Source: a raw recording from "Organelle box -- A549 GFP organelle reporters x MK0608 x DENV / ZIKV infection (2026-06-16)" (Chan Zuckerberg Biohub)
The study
Live A549 human lung adenocarcinoma cells, each well with one GFP organelle marker and one mCherry virus reporter, were imaged with or without dengue or Zika infection, and with MK-0608, an inhibitor of viral genome replication, or its solvent DMSO.

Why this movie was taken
It is one of several fields from the uninfected, MK-0608 (30 µM) well, a no-virus drug control for uninfected DMSO and dengue-infected wells with the same marker. Nobody chose it for what it shows. Top left: GFP-G3BP1, a stress granule marker. Top right: label-free phase, one plane. Bottom left: mCherry pAL40, a dengue infection sensor; from general knowledge, not the record, such sensors are anchored in the endoplasmic reticulum and enter the nucleus when cut by viral protease. Bottom right: merge, GFP green, mCherry magenta. Spinning-disk confocal, 0.353 µm per pixel; four frames, at 0, 6, 12 and 18 h after the first. GFP is a maximum projection that may not span the cells' whole depth. Contrast is fixed, with gamma 0.7; the brightest parts can saturate. Bleaching, drift and focus are uncorrected. Cells can move, divide or detach unseen between frames.

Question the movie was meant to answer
Without virus but with MK-0608, how do the G3BP1 and sensor signals and the cells look over 18 h, and does anything change?

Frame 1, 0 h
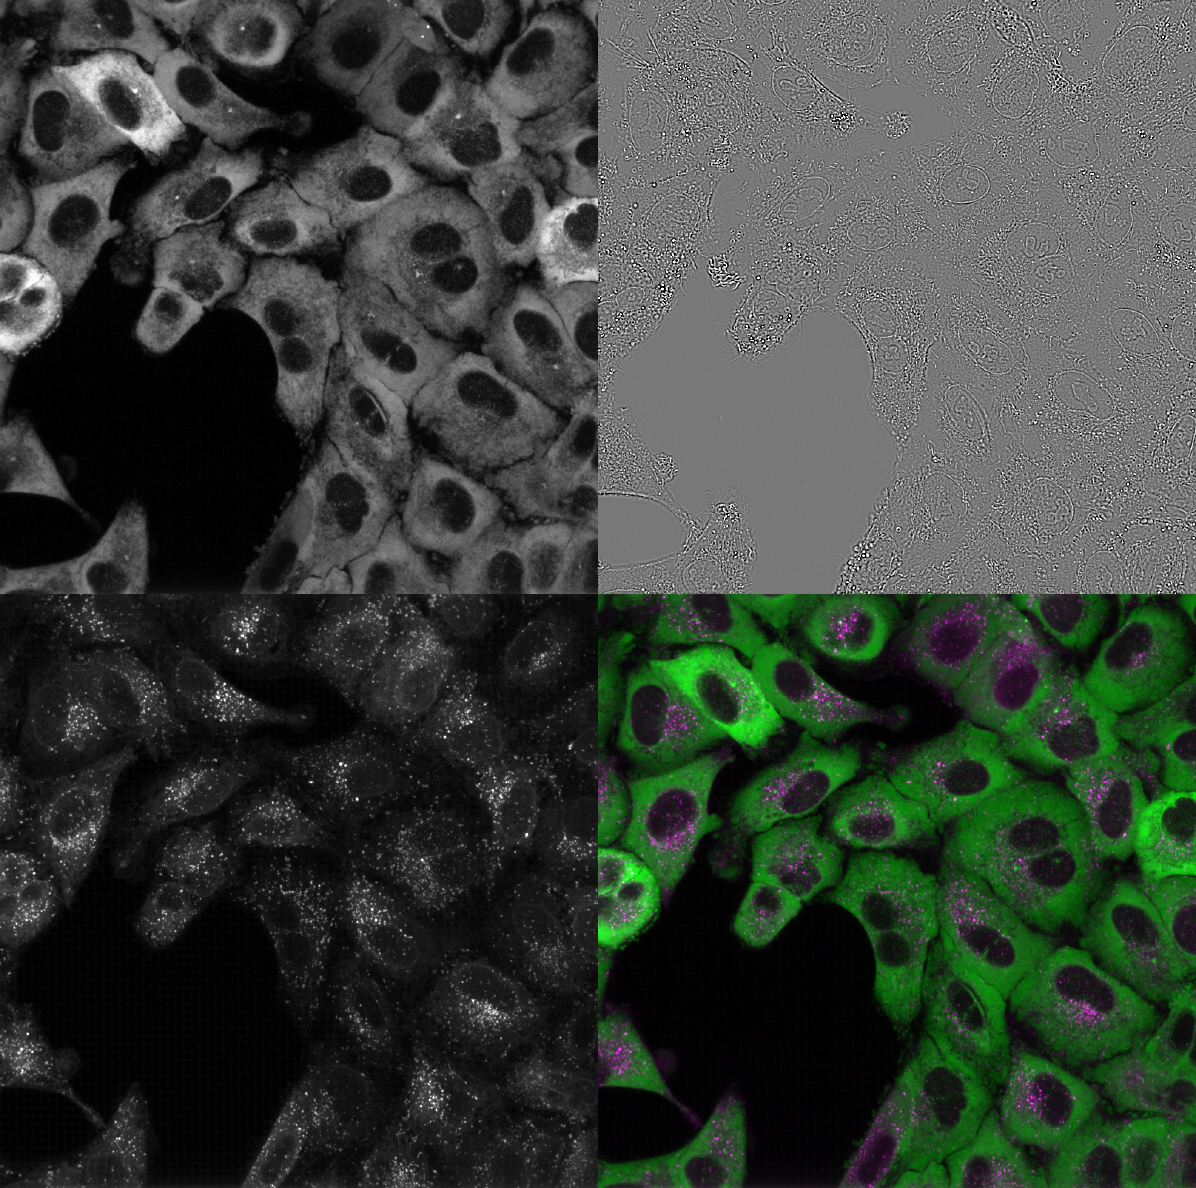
These A549 cells are uninfected, so the movie probes whether MK-0608, a nucleoside analog that blocks viral RNA polymerase, disturbs them on its own. G3BP1 is an RNA-binding protein that normally stays dispersed in the cytoplasm. When translation initiation stalls and untranslated mRNA accumulates, it drives that RNA to condense into stress granules. The dengue sensor should remain tethered to ER membranes unless viral protease frees it to enter the nucleus.

The cells look largely unstressed at the start: GFP-G3BP1 fills the cytoplasm smoothly and spares the nuclei, with only a few small bright specks and no widespread granules. Its level varies between cells, probably reflecting uneven reporter expression.

The sensor gives a faint cytoplasmic haze, thin rims around many nuclei, as expected for a protein in ER and nuclear envelope, and many puncta often clustered beside the nucleus. These are probably lysosomes, where mCherry persists because it resists acid quenching (PMC3931630), though autofluorescence could contribute. Most nuclei are dark. Two neighbouring cells with weak G3BP1 carry more sensor throughout; their nuclei are hazier than most but dimmer than their own cytoplasm, so this looks like high expression, not release.

The cells form a flat, spread epithelial sheet bordering an open gap, and several appear binucleate. The bright, rounded profile at the gap's edge is at least two abutting cells: a thin seam separates their nuclei, which exclude G3BP1, so they are in interphase, perhaps after a recent division. With no earlier frame, drug effects cannot be separated from baseline.

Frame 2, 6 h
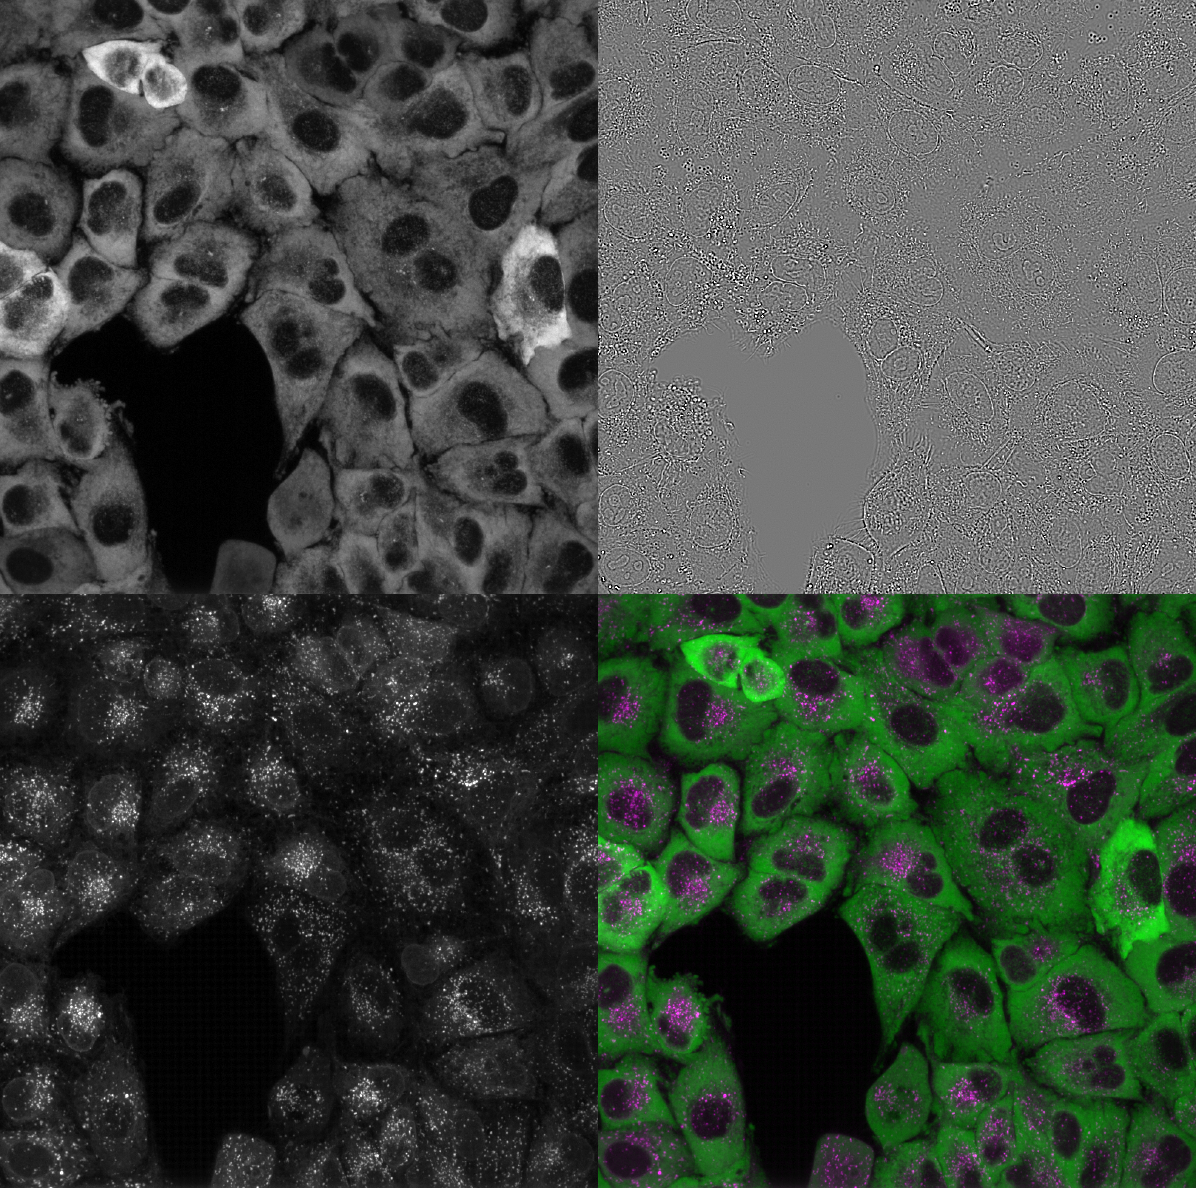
The sheet is closing its gap and probably still dividing, so six hours of MK-0608 has not halted migration. Cells have advanced from the left and below, cutting the visible part of the large gap from about 8,100 to 4,600 µm², and the smaller gaps above and below it have filled. One cell at its edge carries a fringe of small rounded knobs, which look more like blebs or retraction-fibre tips than a broad protrusion; thin lamellae lie on the substrate beside it.

The strongly G3BP1-expressing cell near the top is replaced by two small, equally bright neighbours, most likely daughters. The two weakly expressing cells likewise appear to have become about four, all keeping high sensor throughout the cell. The bright pair at the gap's edge is still two cells divided by a seam, now less intense, as if flattening.

GFP-G3BP1 remains diffuse, so there is no sign of widespread translational arrest. Sensor stays in haze and puncta, its average level within cells up by roughly 15%, and most nuclei remain dark, as expected without viral protease. Two compact cells at the gap's lower edge lack clear nuclear exclusion of G3BP1. In phase they trail thin fibres to the substrate and show no clear nuclear outline, which fits mitotic rounding, though this is not proof.

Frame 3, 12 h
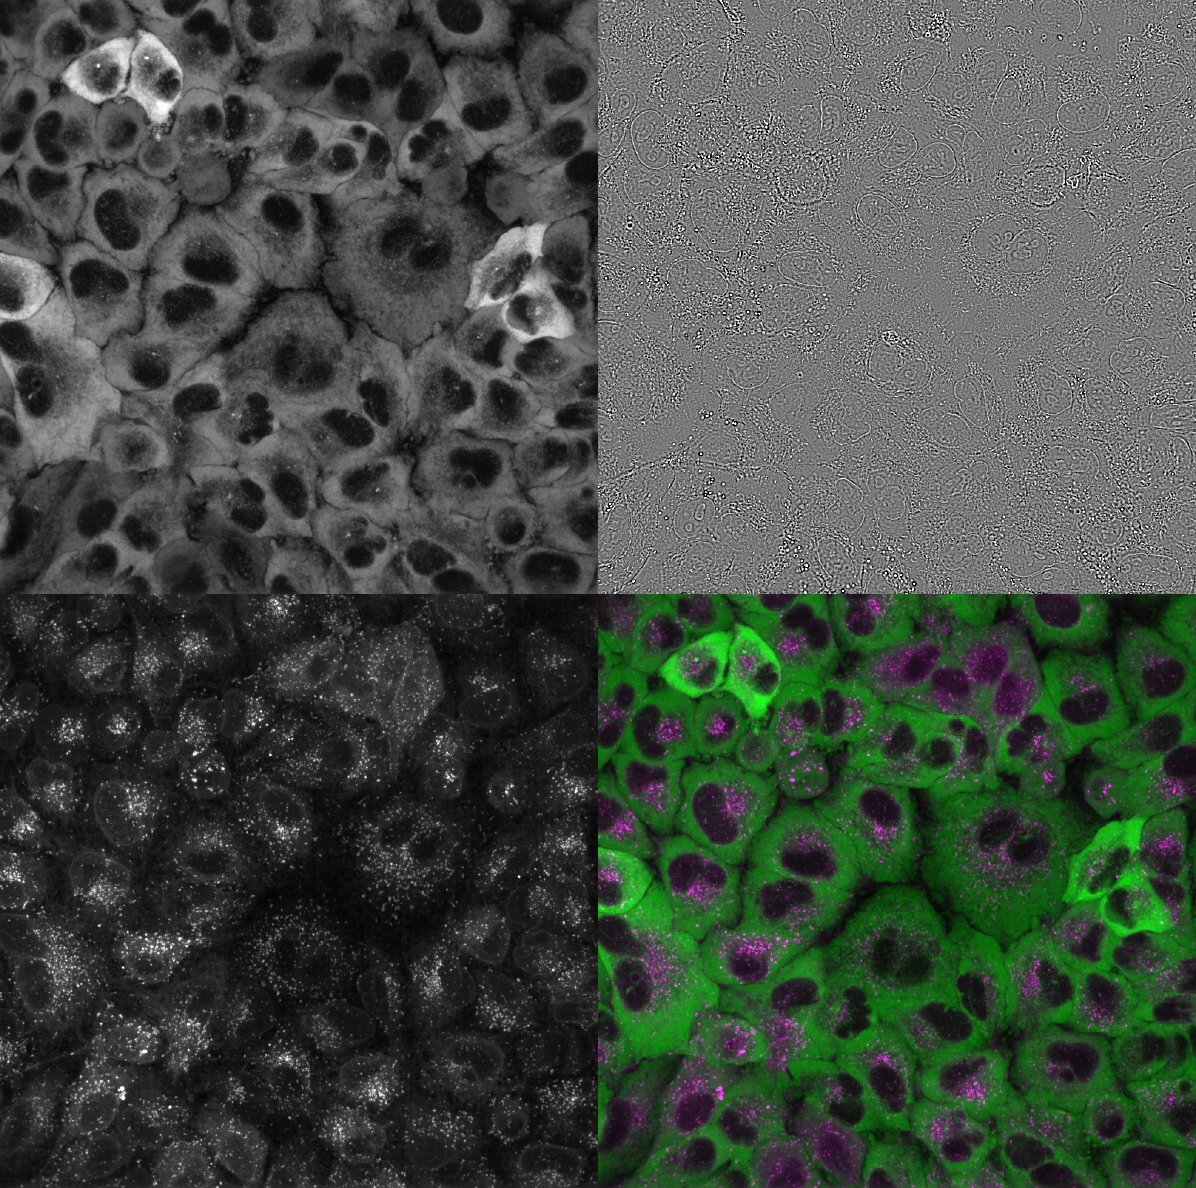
The sheet has now sealed its gap, so 12 h of MK-0608 has stopped neither migration nor spreading. Cells cover the formerly bare substrate, and one tapered binucleate cell from the margin seems to have flattened into a broad disc there. More, smaller cells now pack much of the field; division probably helped, though some may have crawled in. The strongly G3BP1-expressing cell at the right is replaced by two equally bright neighbours, probably daughters, and the bright upper pair has respread, supporting its earlier division.

The large flat cell beside the closed gap still holds two nuclei six hours later, so it is probably truly binucleate. Lobed nuclei elsewhere could reflect faulty mitoses, but uninfected A549 cells in DMSO show them too, so they need no drug to explain them.

GFP-G3BP1 stays diffuse with few specks, giving no sign of a widespread stress-granule response. Sensor puncta remain cytoplasmic. The group of weak G3BP1 expressers still stands out by high sensor throughout, its nuclei mostly no brighter than its cytoplasm. A few compact, rounded cells above the sheet's centre lack clear nuclear exclusion of G3BP1, and small fragments lie beside some: mitosis, crowding or early death are all possible.

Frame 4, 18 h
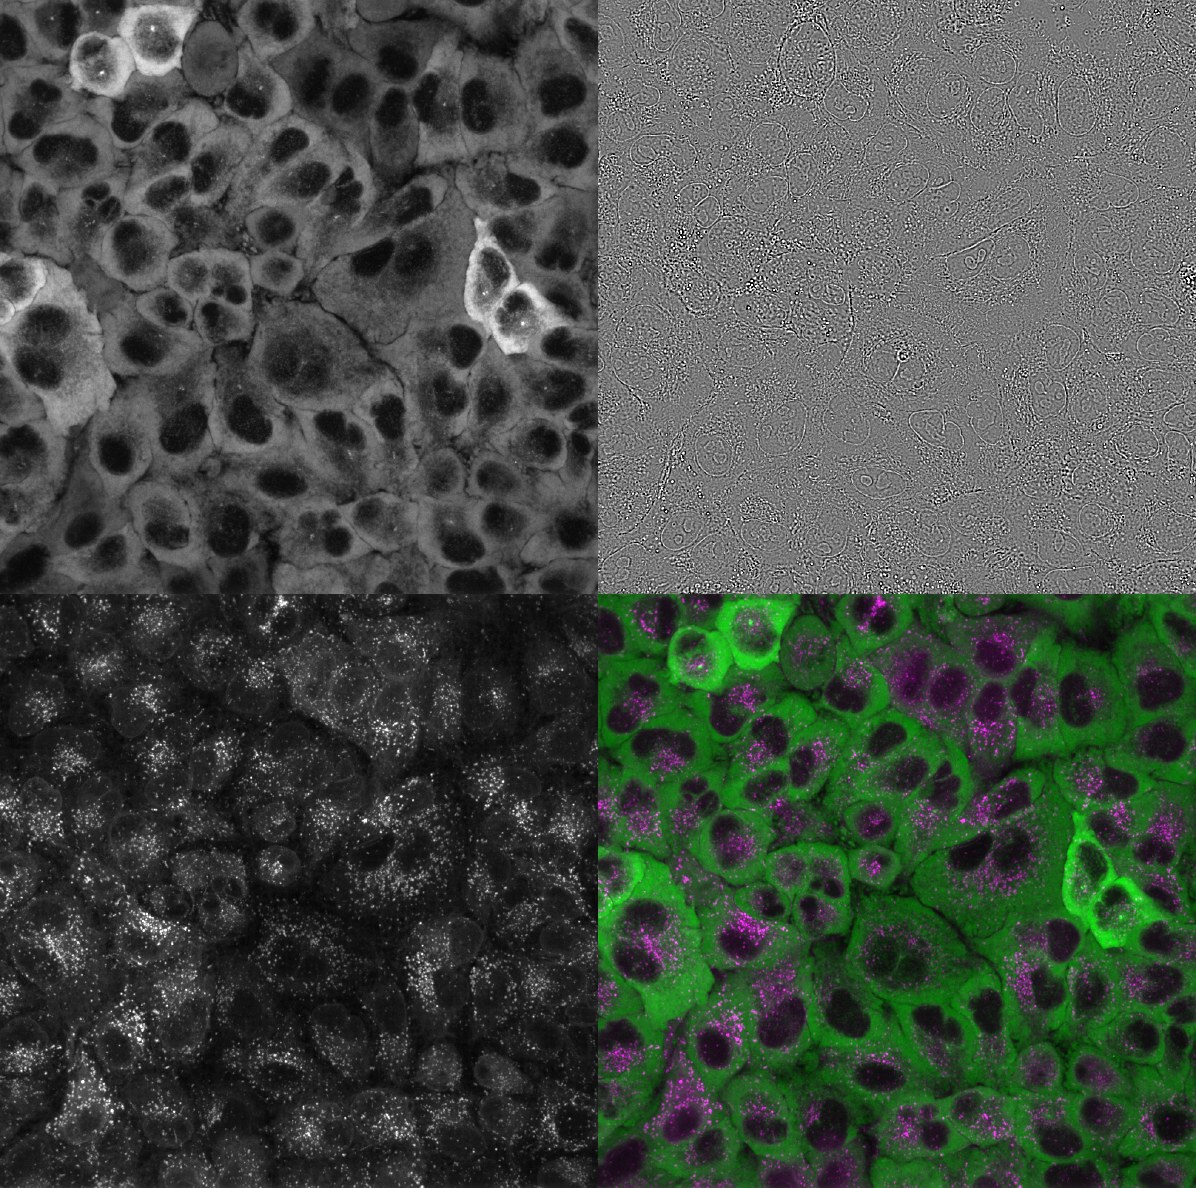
The uninfected cells are now packing a closed sheet rather than crossing bare substrate. The two large cells flanking the former gap meet along a narrow seam, each still with two nuclei, while many neighbours have become smaller and more tightly packed. The bright pairs have not shrunk measurably, though the upper two look rounder in outline.

The rounded cells above the centre that lacked nuclear exclusion of G3BP1 are no longer recognizable, and cells with dark nuclei occupy that region, with some small fragments between cells nearby. Finishing mitosis or dying would both fit, and six-hour gaps hide their fates. A new smooth, oval cell near the top has G3BP1 throughout and no nuclear outline in phase, as expected once the nuclear envelope breaks down in mitosis.

Beside the large central cell, a new cluster of small cells includes lobed or multiple nuclei, perhaps from faulty division. Uninfected cells in DMSO show such nuclei too, so this need not reflect MK-0608.

G3BP1 stays diffuse with sparse specks, so no widespread stress-granule response is seen at any of the four time points. Sensor stays mostly in cytoplasmic puncta and haze, but its average level within cells is now about 40% above 0 h. The weak G3BP1 expressers remain the group with the most even haze, in nucleus and cytoplasm alike, so the rise reads as more reporter, thicker cells or focus, not protease release.

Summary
Uninfected A549 cells under MK-0608 kept migrating and probably dividing, turning a gapped epithelial sheet into a closed, crowded one. At 0 h, spread cells bordered a large gap of about 8,100 µm² in view. By 6 h they had narrowed it to about 4,600 µm² and filled two smaller gaps. By 12 h the sheet was closed, and by 18 h many cells were smaller and more tightly packed. Strongly G3BP1-expressing cells were replaced by equally bright pairs by 6 and 12 h, most simply explained by division. No division was caught directly, but compact cells at 6 h and an oval cell at 18 h, with G3BP1 throughout and no nuclear outline in phase, look mitotic.

G3BP1 condenses with untranslated mRNA when translation initiation stalls. Here it stayed diffuse and cytoplasmic with sparse specks, arguing against a widespread stress-granule response at the sampled times. The sensor, which viral protease should release to the nucleus, stayed mainly in cytoplasmic puncta, probably lysosomes, with haze and nuclear rims that fit ER anchoring. A group with weak G3BP1 near the top carried high sensor in cytoplasm and nucleus alike.

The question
Largely answered for gross effects. All four frames show diffuse G3BP1, with no widespread granules, and sensor that remains mostly punctate and cytoplasmic, so neither pattern clearly changes. Dengue-infected DMSO cells show both readouts can respond: their nuclei fill evenly with sensor from 6 h, and a few cells form bright G3BP1 granules by 12 and 18 h. The sensor's average level within cells did rise, by about 40% over 18 h. Two other fields of this well changed by about -8% and +15%, and two uninfected DMSO fields by about 0 and +23%, so the rise is not a consistent drug effect.

The gap narrows by 6 h and closes by 12 h. Both DMSO fields also largely closed their gaps by 18 h and kept diffuse G3BP1, so the drug did not abolish migration, and probably not division, nor cause obvious mass death. Gap sizes differed at the start, so a milder slowing cannot be excluded. Granules or deaths between frames would be missed, small intensity changes are unreliable because bleaching and focus are uncorrected, and each condition is only one well.

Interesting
1. Several cells hold two nuclei at 0 h, one large one still does at 18 h, and a cluster with lobed or multiple nuclei appears by 18 h. Faulty mitosis or cytokinesis is possible. DMSO fields also contain binucleate and lobed cells, so I am confident of the nuclei and doubt a drug role, though their frequency was not counted. Imaging DNA every 5 to 10 minutes with and without drug would test it.

2. Sensor puncta scatter widely in the large flat cells but cluster beside the nucleus in many small ones. If they are lysosomes, cell spreading may set their position. The difference looks real, but its cause is a guess. LAMP1 and centrosome labelling, on micropatterns of different area, would test it.

3. Weak G3BP1 and high sensor persist together in a group near the top, probably a lineage. The sensor is raised in cytoplasm as well as nucleus, and the nuclei are mostly no brighter than the cytoplasm, so the nuclear haze is poor evidence for release. Inherited differences in expression of the two reporters fit best; simple GFP bleed-through would predict the opposite. Signal from ER above and below the nucleus, or some free mCherry, could add to it. Lineage tracking and blotting sorted cells for sensor fragments would separate these.

